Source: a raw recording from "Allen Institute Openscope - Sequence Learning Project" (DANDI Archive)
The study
Head-fixed mice on a running wheel passively watch three 2 s greyscale natural movie clips (A, B, C). Training sessions repeat A-B-C; sessions before and after use random order with grey screens. Four visual cortical areas are imaged at two depths each, to ask whether neurons come to predict a learned sequence.

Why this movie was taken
One of many recordings, not chosen for what it shows. Random-order session, 2 earlier training sessions on record, 27 min in. Awake female mouse, 109 days old, Cux2-CreERT2;Camk2a-tTA;Ai93(TITL-GCaMP6f). Two-photon, single plane, primary visual cortex (V1), 258 µm deep. GCaMP6f in upper-layer excitatory neurons brightens when a cell fires. Left: fluorescence, fixed contrast. Right: same field as dF/F against each pixel's median in this clip, 0% black to +93% white; flickering speckle is noise. 142 frames, about 0.42 s apart, 4 raw frames averaged each; smoothed, motion-corrected by the authors; 1.18 µm per pixel. Onsets (s): A -1.2, 10.8, 24.8, 26.8, 28.8, 36.9, 48.9, 56.9, 58.9; B 0.8, 4.8, 6.8, 16.8, 30.8, 34.9, 38.9, 40.9, 44.9; C 12.8, 14.8, 20.8, 32.8, 50.9, 54.9; grey 2.8, 8.8, 18.8, 22.8, 42.9, 46.9, 52.9. Wheel: running (3 s means 10-49 cm/s) until about 36 s, then about 0.

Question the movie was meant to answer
Which cells, if any, change brightness, when, and is this related to clip identity, grey screen or running?

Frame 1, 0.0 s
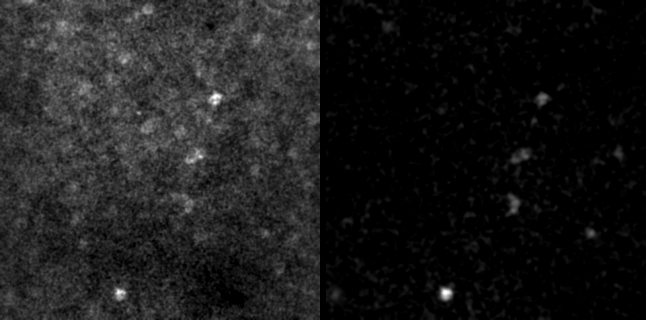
This plane holds excitatory neurons of mouse V1, probably deep layer 2/3 at 258 µm, where Cux2 drives GCaMP6f. These cells combine thalamic input relayed through layer 4 with local recurrent, inhibitory and top-down signals. Spikes open calcium channels, and calcium binding brightens GCaMP6f; the signal then decays over several hundred milliseconds, so each frame reports recent firing rather than single spikes. In other work, upper-layer V1 cells fire sparsely, each driven by particular features in a particular patch of the visual field, and running often raises their gain. Random clip order with grey gaps lets clip preference be separated from sequence expectation, while the stop near 36 s offers a test of running.

The mouse is now running, 1.2 s into clip A, and the population is in a sparse state. One isolated soma has by far the largest dF/F; a second soma, a touching pair and a cell close to that pair are moderately above their medians, and a few others are faintly raised. Most other somata, visible by baseline fluorescence as dim discs or rings, sit near their medians. The active few may be driven by clip A, but running or spontaneous firing would look the same in one frame; only repeats of A can tell.

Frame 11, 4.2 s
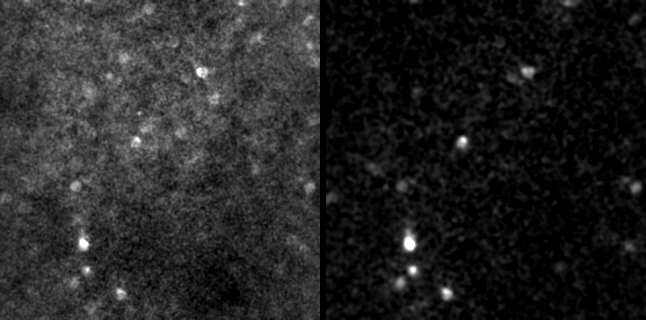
The active group turns over within seconds as clip A gives way to B and then grey, so most of these cells fire briefly rather than tonically. The isolated soma is the exception: it stays bright through all three, which weakens the earlier idea that A drives it and suggests ongoing firing.

A soma near the earlier pair is bright by 0.8 s, too early to credit B, then fades by 2.9 s. Late in B, at 2.1 s, a top-border neuron bursts to about 85% dF/F from silence and about a dozen cells are modestly raised. The diffuse neuropil signal, from many axons and dendrites, climbs from about 9% below its clip median at B's onset to 9% above. Somata and neuropil quieten as grey begins, consistent with loss of visual drive. Another soma builds from 0.8 s, peaks at 2.5 s, dips to a low at 3.8 s, then flares at 4.2 s with a short extension beside it, perhaps its dendrite.

Grey is not silent: 1.4 s into it, several more somata are bright, two of them next to the flaring cell, and the neuropil rises again. The mouse is still running, so running-related input, a delayed response to clip offset or spontaneous recurrent firing are all possible; later grey periods can separate them.

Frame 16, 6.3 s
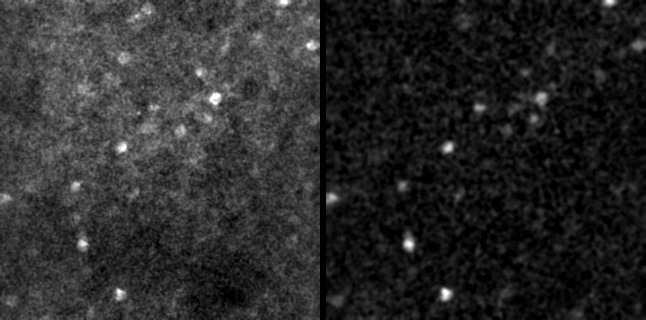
Two neurons fire strong bursts as grey ends, then clip B recruits a succession of weaker responders, some of which had also fired in the previous B. The upper burster was already raised during grey; the other, above the earlier flaring cell, was only faint. Both surge at 4.6 s, nominally before B starts at 4.8 s. Frame averaging leaves some timing slack, but ongoing firing or running-related input fits at least the first cell better than B. Their signals take over a second to fade, longer than GCaMP6f needs after one spike, so each probably fired a train. The flaring cell's two neighbours also fade, while the flaring cell declines more slowly.

Within B, different somata light in turn: an elongated one at 5.5 s, a pair near the upper burster at 5.9 s, then about a dozen at 6.3 s. This turnover fits neurons tuned to particular moments of the clip. The top-border neuron is the clearest match: it peaks 1.5 s into this B and peaked 1.3 s into the last one. The neuropil also swells mid-clip again, to about 20% above its median, as expected if B drives many local and incoming fibres. B repeats at 6.8 s, which will show whether the same cells return.

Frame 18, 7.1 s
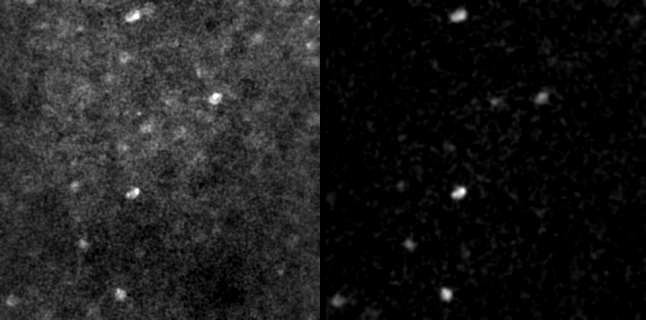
The active set turns over again as one B ends and the next begins: most late-B responders fall silent while two neurons fire strongly. One, beside a dimmer neighbour near the field's edge, is bright by 6.7 s, nominally just before the 6.8 s onset, so the final part of the first B or ongoing firing explains it better than the repeat. The other surges by 7.1 s, about 0.3 s into the second B. It is the elongated soma that fired at 5.5 s, 0.7 s into the first B, and had fallen nearly silent in between. Firing early in both Bs makes a visual response to the opening scenes more likely, though two events cannot exclude spontaneous firing.

Most of the modestly raised cells from 6.3 s have faded, while two somata remain clearly raised through the changeover. The neuropil also falls back late in this B, as it did late in the one before, so the fall follows the clip and probably reflects weaker visual drive to local axons and dendrites. Running continues throughout, so running alone does not explain which cells switch. The late-B group can be tested again near 8.3 s.

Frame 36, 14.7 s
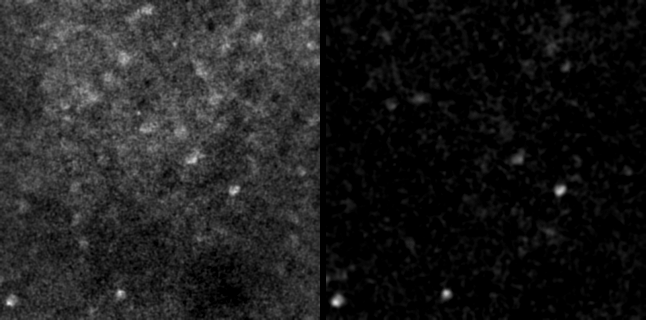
The population stays sparse, with brief firing handed from cell to cell while one neuron stays active across clips and grey. That soma, isolated near the field's edge and already bright at 7.1 s, is raised throughout B, grey, A and C, though weaker in C. Sustained firing, perhaps helped by running, explains it better than tuning to any clip.

The edge cell beside the dim neighbour brightens further by 8.4 s, then is almost silent 0.9 s into grey, so B may be driving it. The elongated neuron peaks at 7.6 s, 0.8 s into this B and close to its phase in the last one, and has mostly faded by 8.4 s. Only a few cells are weakly raised then, so the late-B group, including the top-border neuron, does not return.

During grey, one neuron fires strongly at 9.7 s amid quiet neighbours, and another at 10.1 s. A recruits only weak responders until 12.6 s, when a touching pair of somata flares 1.8 s into the clip. In C's first showing, two corner somata light at 13.4 s, then fade as others take over by 14.7 s, possibly following different scenes. Neither leading late responder is exclusive to C: the brightest belongs to the pair that flared in A, and the lower corner soma had been raised during B.

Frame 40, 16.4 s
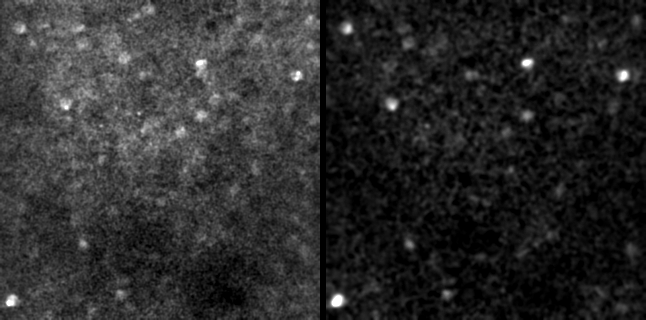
The second showing of C recruits a fuller succession of brief firing, as expected if different scenes drive differently tuned neurons. About 0.3 s into C, one central soma flares while the strongest central responder from 14.7 s fades. Two neurons on one side of it join by 15.6 s, along with two more distant ones. Its neighbour on the other side, weakly raised then, surges at 16.0 s with an upper corner cell as the first responders decline. By 16.4 s, three separate somata dominate among the newcomers: one above this group and one near each side of the field. The order is not a steady sweep, so shifting visual or recurrent input fits better than activity spreading along the row.

Several of these cells had fired more weakly at the same moment of the first C. The neighbour that surges 1.2 s into this clip was slightly raised at 13.9 s, 1.1 s into the last one. The soma above the group and one side soma, both bright 1.6 s into this clip, were raised at 14.3 s, 1.5 s into the last. This supports scene-locked tuning with variable gain; C at 20.8 s can test it.

The lower corner neuron outlasts the turnover, already raised before this C began and still bright at 16.4 s, while the other lower soma gradually fades. Running continues and may raise gain, but does not by itself explain the order.

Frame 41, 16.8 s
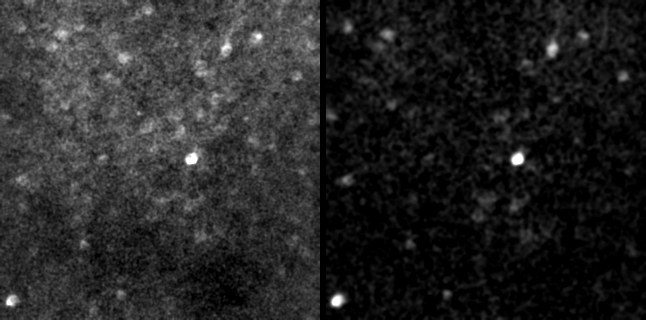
The active group turns over sharply as C gives way to B: the three somata that dominated late C lose most of their signal within one frame, while a central neuron that was near its median fires strongly. So large a rise within about 0.4 s suggests a burst of several spikes, and the rapid fading of the other three suggests that they had stopped firing or slowed sharply before C ended.

An elongated soma in the upper field brightens too, with a faint process above it that may be its dendrite, and a few other upper cells are modestly raised. B begins nominally at this frame, leaving little time for retinal-to-cortical delay and indicator rise. The central cell was also raised, more weakly, at 14.7 s, as the previous C ended, so the last images of C explain its burst better than B, though spontaneous firing remains possible. Its behaviour at the end of C near 22.8 s can test this.

The lower corner neuron stays bright through the change, so its firing does not simply follow the clip switch.

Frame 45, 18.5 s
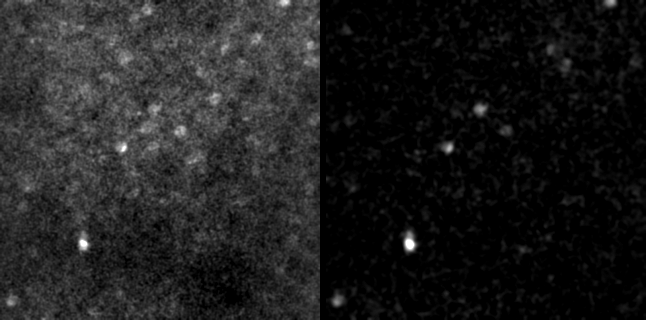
Clip B drives a thin relay of firing that repeats part of the earlier B response, with one neuron below the central group sustaining its signal. That cell, weakly raised at B onset, surges by 17.7 s, about 0.9 s into the clip, and stays bright through 18.5 s, longer than a single spike would explain, so it probably keeps firing. It also built up through the first B. The short extension above it is strongest at 18.1 s and may be its proximal dendrite filling with calcium, though an overlapping neighbour could look the same.

Meanwhile the central burster declines steadily and is mostly gone by 18.1 s, as expected if it fired briefly around the clip change and its calcium then cleared. The corner neuron fades more slowly.

At 18.1 s, 1.3 s into B, a neuron just above the burster flares, then drops within one frame as two others nearby strengthen. The same three fired in the same order in the B at 4.8 s, at 1.1 and then 1.5 s. The top-border neuron fires for a third time, again 1.3 s into B, having peaked at 1.3 and 1.5 s in two earlier showings. The B at 6.8 s recruited neither, so the response is scene-locked but unreliable. The B at 30.8 s can test it again.

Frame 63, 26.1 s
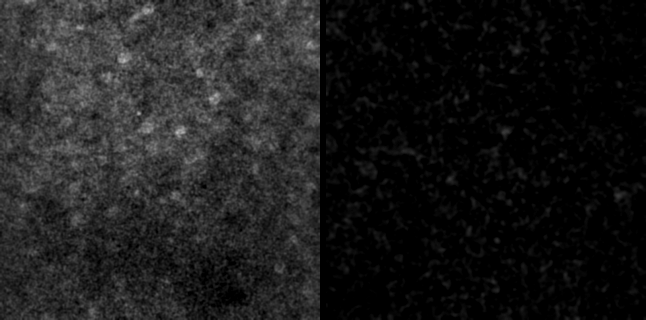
V1 partly repeats its earlier response to C, then drops to near silence through a second grey and into A. The sustained lower neuron falls to a weak signal 1 s into the first grey, so its firing stopped or slowed sharply around the end of B. Two neighbouring lower cells are raised during that grey and still raised at 21.0 s, so their activity began before C.

Within C, cells from the showing at 14.8 s return in the same order, mostly weaker. Two central neurons rise at 0.6 s into the clip (0.8 s before), the central neighbour and the upper corner cell at 1.1 s (1.2 s before), and the soma above that group at 1.5 s (1.6 s before). The upper corner cell is nearly as strong as before. The central burster rises modestly at 22.7 s, just as C ends, where it was also active in the two earlier Cs. So much agreement in order and timing favours scene-locked visual drive with variable gain. The central soma that opened the earlier sequence and both side somata are missing.

The sustained lower neuron and the lower corner neuron also brighten again in C; both corner cells have dropped sharply by 23.5 s. At 1.3 s into A, only faint signals remain. Running continues, so it cannot alone sustain firing.

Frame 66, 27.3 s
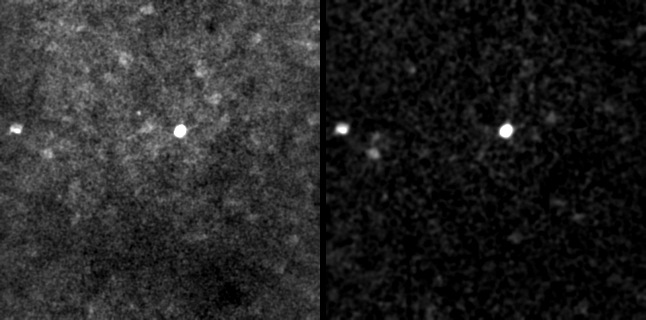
Near silence late in the first A gives way to strong firing in two widely separated neurons as A repeats at 26.8 s. Two other neurons on the opposite side of the field from the edge responder are modestly raised at 26.5 s, 1.7 s into the first A. The upper one fades by 26.9 s; the lower lasts slightly longer, then becomes faint.

By 27.3 s, about 0.5 s into the repeat, a central soma and one at the edge surge together, with a neighbour of the edge cell weaker. Such large jumps within one frame suggest several spikes each, probably from shared input rather than firing passed between them. Neither is tied to A: the central soma is the one that flared early in C at 15.1 s and mid-B at 18.1 s, and the edge cell fired at the end of C at 22.7 s. Both are also faintly raised at 26.9 s, early for a visual response, so spontaneous firing remains possible.

The edge cell's weaker neighbour is a better candidate for visual drive, having also risen 0.4 s into the first A. The neuropil brightens briefly at that same point of both showings, so A's opening probably drives many fibres. A starts again at 28.8 s, so a return near 29.3 s would support visual locking.

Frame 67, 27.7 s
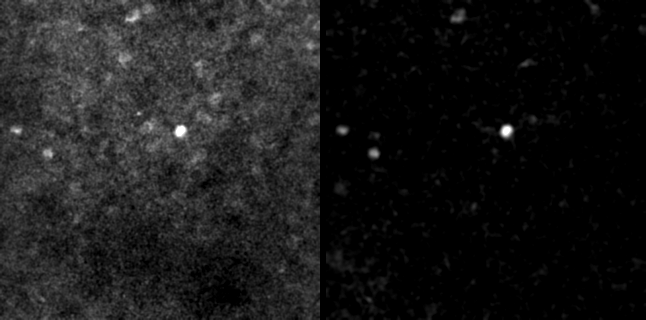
The two neurons that surged together now part ways: the edge cell's firing stops or slows sharply, while the central soma stays strongly raised 0.9 s into the repeat of A. The edge cell loses roughly half its dF/F in one frame, about as fast as GCaMP6f clears calcium after a short burst. The central signal shrinks only a little, but because it saturates the display, continued firing cannot be told apart from slow clearance of a larger burst. Their shared onset may thus reflect common input, with each cell's own drive or inhibition setting how long it fires.

The edge cell's neighbour holds or rises slightly and now outshines it, so it was not simply picking up the edge cell's light. A soma near the upper border also becomes modestly raised, a possible response to a later scene in A. The neuropil rise has already reversed, as it did after the opening of the first A, which fits a brief visual response at A's opening better than lasting recruitment.

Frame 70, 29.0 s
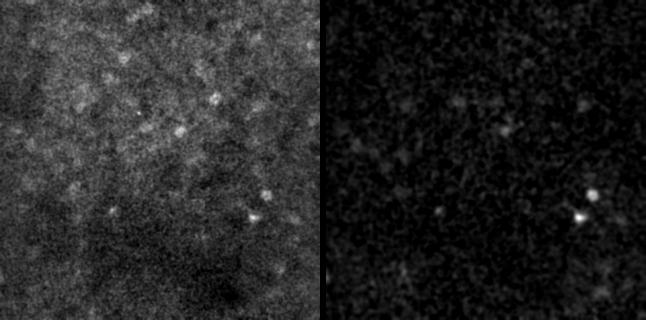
The second A recruits more cells midway through than the first did, then firing passes to a small group across the field. By 28.2 s, 1.4 s into the clip, a lower neuron surges from near its median, the central cell's upper neighbour joins, and several other somata rise weakly. The first A was nearly silent at this phase, so the clip's images alone do not explain this; running gain or recurrent state may vary between repeats. The edge cell also rebounds, showing that its earlier decline was a pause between bursts, while its neighbour has dropped out.

The central signal now decays steadily, consistent with calcium clearance after a burst. By 29.0 s the lower neuron is nearly dark too, whereas a side neuron, active from 28.6 s, persists and a second soma beside it lights. The side neuron is the lower of the two cells raised 1.7 s into the first A, and it returns 1.8 s into the second, a modest sign of late-A tuning; its new partner is a different cell. The third A began only 0.2 s ago, too recently to explain these two easily, and the central-edge pair has not yet returned.

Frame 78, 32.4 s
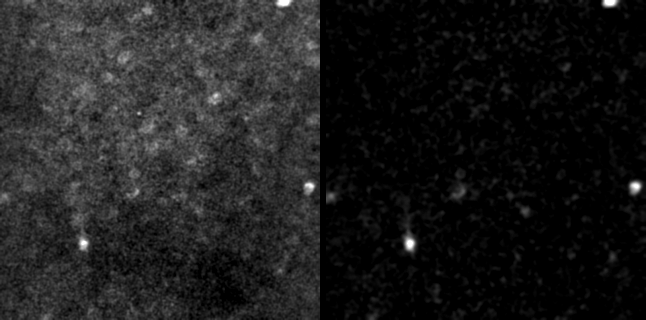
V1 answers the third A with a mid-clip wave of firing, then B revives several neurons from its first showing. The central-edge pair does not return at 29.4 s, weakening the idea that A's opening drove it. An upper-edge cell bursts then, followed at 29.8 s by the upper-border soma, 1.0 s into A; it was also raised 0.9 s into the second A. By 30.3 s a central pair and several weaker cells are active. The second A's wave used mostly different cells, so the two waves are only weak evidence for scene-linked drive.

Neighbours then fire at different times: a soma touching the lower central cell replaces it by 31.1 s, and another beside that joins by 31.9 s.

In B, the lower neuron with a process above it is bright by 31.5 s and stronger by 32.4 s. It is the cell that surged 0.9 s into the B at 16.8 s and also rose in the first B. The top-border neuron surges 1.6 s into the clip, its fourth firing at 1.3-1.6 s into B, and a side-edge cell strengthens as it did weakly in the first B. With the two central neighbours also repeating, the population pattern resembles that of the B half a minute earlier (correlation 0.53), which visual drive explains better than chance firing.

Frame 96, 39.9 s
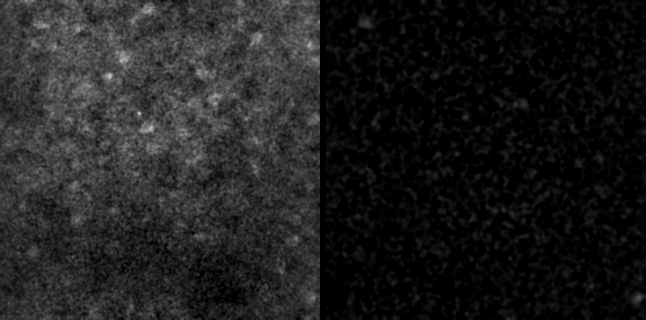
V1 hands firing from late-B cells to a strong late-C set, then quietens around the stop in running. By 33.6 s, 0.8 s into C, the top-border cell is silent and the lower and side-edge neurons are well down, consistent with calcium clearance after bursts. An edge neuron bursts at 34.0 s. At 34.9 s two upper neurons are intensely active, with a third upper cell and a lower side pair weaker. B starts nominally then, so late C or ongoing firing explains them better.

By 36.1 s the two have mostly faded. Single cells then fire briefly, one moderately at 37.0 s, and from 37.8 to 39.9 s almost nothing fires. Less running-related gain may contribute, but activity had already fallen by 36.1 s, around the stop. The neuropil tells a different story: it dims through A, as in earlier As, then climbs about 20% by 39.5 s, 0.6 s into B, as in most earlier Bs. Visual drive therefore probably still reaches V1 while these somata stay quiet.

The lower neuron and the top-border neuron, which fired in several Bs during running, are silent throughout the B at 34.9 s and still silent 1.0 s into the next. Their tuning may depend on running or another slow change in state.

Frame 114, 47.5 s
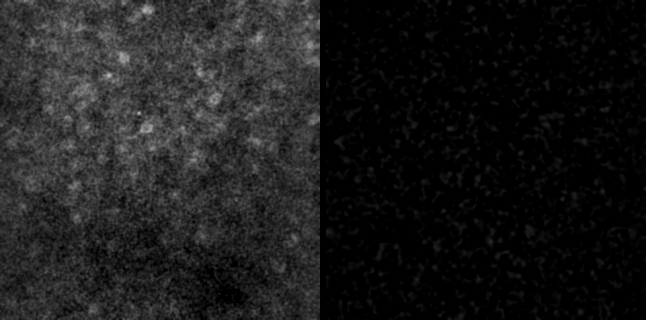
V1 fires strongly again with the mouse stationary, then falls quiet as grey returns, so running is not needed for these bursts and the lull near 39.9 s cannot be blamed simply on the stop. At 41.2 s, 0.3 s into the second B, an edge neuron and an inner one are active. The edge cell weakens by 42.4 s as the inner cell's lower neighbour joins.

In grey, at 43.7 s, the edge cell surges with a faint neurite-like extension, and another inner neuron below the now-silent pair fires intensely. This could be an offset response or recurrent firing; both have dimmed by the next B.

At 46.2 s, 1.3 s into B, the pair's lower member returns, close to its phase at 42.4 s (1.5 s). It was also raised at 36.1-36.6 s, 1.2-1.7 s into the B that began as running slowed. A second, upper central neuron shows weaker rises 0.7-0.9 s into the same three Bs, at 35.7, 41.6 and 45.8 s. So B tuning persists at rest, but in different cells from those that followed B during running. Two neurons on the opposite side join at 46.2 s without a match in the previous B. At 47.5 s, 0.6 s into grey, none is raised, so this grey does not repeat the earlier burst.

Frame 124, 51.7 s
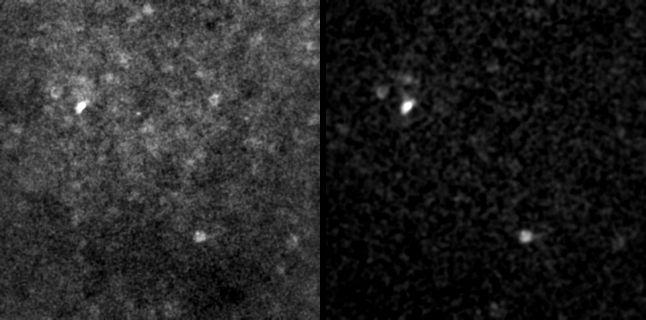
V1 climbs out of the grey-screen silence while the mouse stands still, and one neuron fires in both clip A and C. Before A starts, at 48.8 s, a top-border cell, a side-edge cell and an inner cell are already raised, so clip onset did not start them; recurrent or other non-visual input is likelier.

By 49.6 s, 0.7 s into A, a different upper cell and a neuron on the side-edge cell's side of the field are active. The upper cell soon fades. The other, which is the upper member of the earlier inner pair, waxes and wanes to 50.9 s, falls low at 51.3 s and then surges by 51.7 s, which requires renewed spiking rather than slow calcium clearance. Two dimmer neighbours join it, and a distant lower neuron lights with a process beside it, perhaps a dendrite. This is 0.8 s into C; the C at 54.9 s can test it.

At 50.4 s, 1.5 s into A, no central pair returns, weakening the scene-linked mid-A wave, unless that wave needed running. The neuropil rises about 15% within 0.4 s of C's onset, as at several earlier clip onsets, so a visual response of local fibres is likely.

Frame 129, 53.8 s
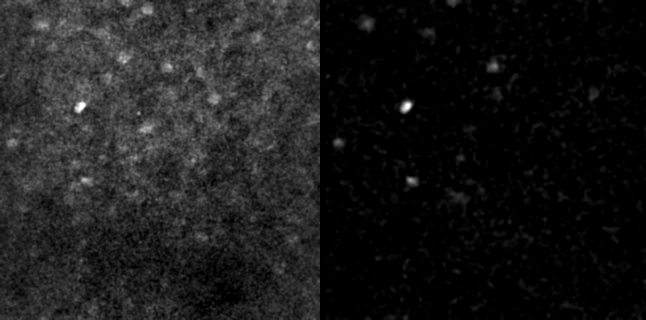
The side neuron fires in separate bursts across the change from C to grey, while other V1 cells take brief turns around it. Its signal falls sharply at 52.1 s and stays moderate at 52.5 s, then surges at 53.0 s with faint thin processes, probably calcium-filled dendrites. Grey began only 0.1 s earlier, so late C or ongoing recurrent drive explains the surge better than clip offset. Having been active in A too, this cell looks poorly tied to one clip.

An upper neuron flares at 52.5 s, 1.6 s into C, with a weaker neighbour that soon vanishes; its own decline through grey fits calcium clearance. A lower-side cell peaks with it, as the distant lower neuron fades.

By 53.8 s, 0.9 s into grey, an edge cell and a lower cell have newly brightened, so firing persists without the movie or running. The diffuse rise at 51.7 s was transient, not lasting recruitment.

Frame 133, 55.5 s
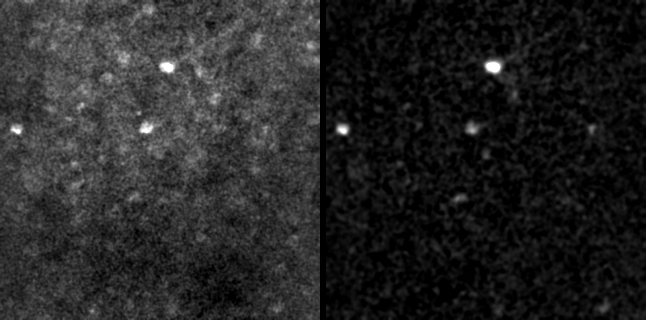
V1 fires strongly late in the grey screen with the mouse still stationary, so neither a movie nor running is needed to start these bursts. By 54.2 s, 1.3 s into grey, a central neuron surges from near its median. The upper neuron that flared at 52.5 s, by then decayed to a faint signal, brightens sharply again. Both strengthen by 54.6 s, and thin processes near the upper soma are probably its calcium-filled dendrites. The inner neuron that burst 0.8 s into the grey at 42.9 s also fires, more moderately, at 54.2 s. Spontaneous recurrent or top-down input fits this long delay better than a simple offset response, though one cell active in two greys hints at some lasting response to the blank screen.

A neuron at the field's edge, just above the edge cell of 53.8 s, is faintly raised before C and strong by 55.1 s, only 0.2 s into it. C may add drive but probably did not start the firing. The central signal then decays as calcium clears, whereas the upper cell dips and rebounds by 55.5 s, suggesting renewed spiking.

The brightest cell at 53.8 s, the side neuron, fades almost completely. It has not returned 0.6 s into C; its earlier surge came at 0.8 s, so the repeat test remains open.

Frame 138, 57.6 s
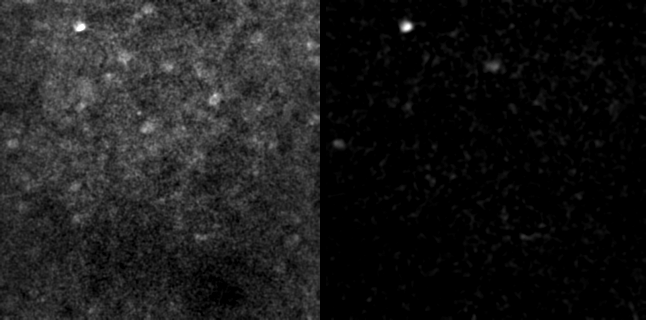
V1 hands firing through a thin succession of cells during C, then one upper neuron bursts and the population quietens in A. At 55.9 s, 1.0 s into C, a neuron below the central cell peaks. It fades by 56.3 s as its close neighbour lights, and that cell is gone by 57.2 s. No side neuron surges at this phase, weakening the case for its C tuning.

The upper burster dims over about two seconds, fitting calcium clearance with perhaps a little residual firing. At the edge, firing may pass to the cell just below as the first fades.

By 56.7 s another upper neuron surges from near its median, with thin processes that are probably calcium-filled dendrites. It is one of the two that burst as C ended at 34.9 s, and A starts 0.2 s later, so the last scenes of C are a plausible driver; it was quiet at the end of C at 52.9 s. A brief flash in a second upper cell fits better still: this soma was also active 1.5-1.6 s into the Cs at 12.8, 14.8 and 20.8 s, and now fires at 1.8 s. That would make its late-C response survive the stop in running. The first cell's decline by 57.6 s suggests its burst is over.

At 0.7 s into A only three somata stand out, and the neuropil dims as in earlier As.

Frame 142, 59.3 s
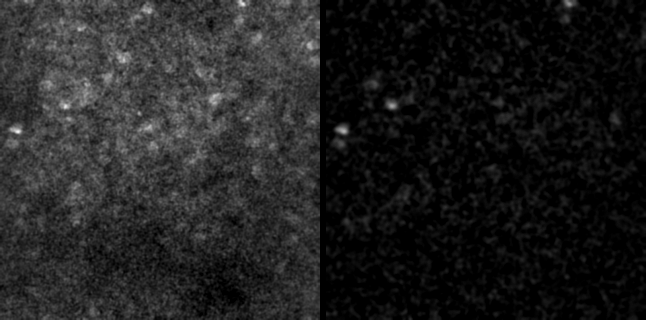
V1 stays sparse through most of clip A, with one edge neuron providing the main burst, then a new small group starts firing around the repeat of A. This neuron, just above the weakly raised edge cell, brightens by 58.0 s, peaks at 58.4 s, 1.5 s into A, and declines by 59.3 s, as expected when a spike train ends and its calcium clears. It is probably the edge cell that fired around grey and C near 55 s, so it seems poorly tied to one clip. The upper burster fades by 58.4 s, supporting a finished burst.

No central wave joins at this mid-A phase, again weakening clip-locked recruitment of that wave unless it needs running. A central neuron flashes at 58.8 s, 1.9 s into A, and has mostly faded one frame later. It showed fainter rises around the end of both earlier stationary As, so late-A drive is possible. By 59.3 s, 0.4 s into the repeat, a neuron inward of the edge cell and one at the top border newly brighten, each with a fainter cell nearby. The top-border cell also fired 0.3-0.5 s into the As at 36.9 and 48.9 s, though not at 56.9 s, which favours a visual response to A's opening. The inward cell fired late in C at 14.3 and 16.4 s, so it is not selective for A.

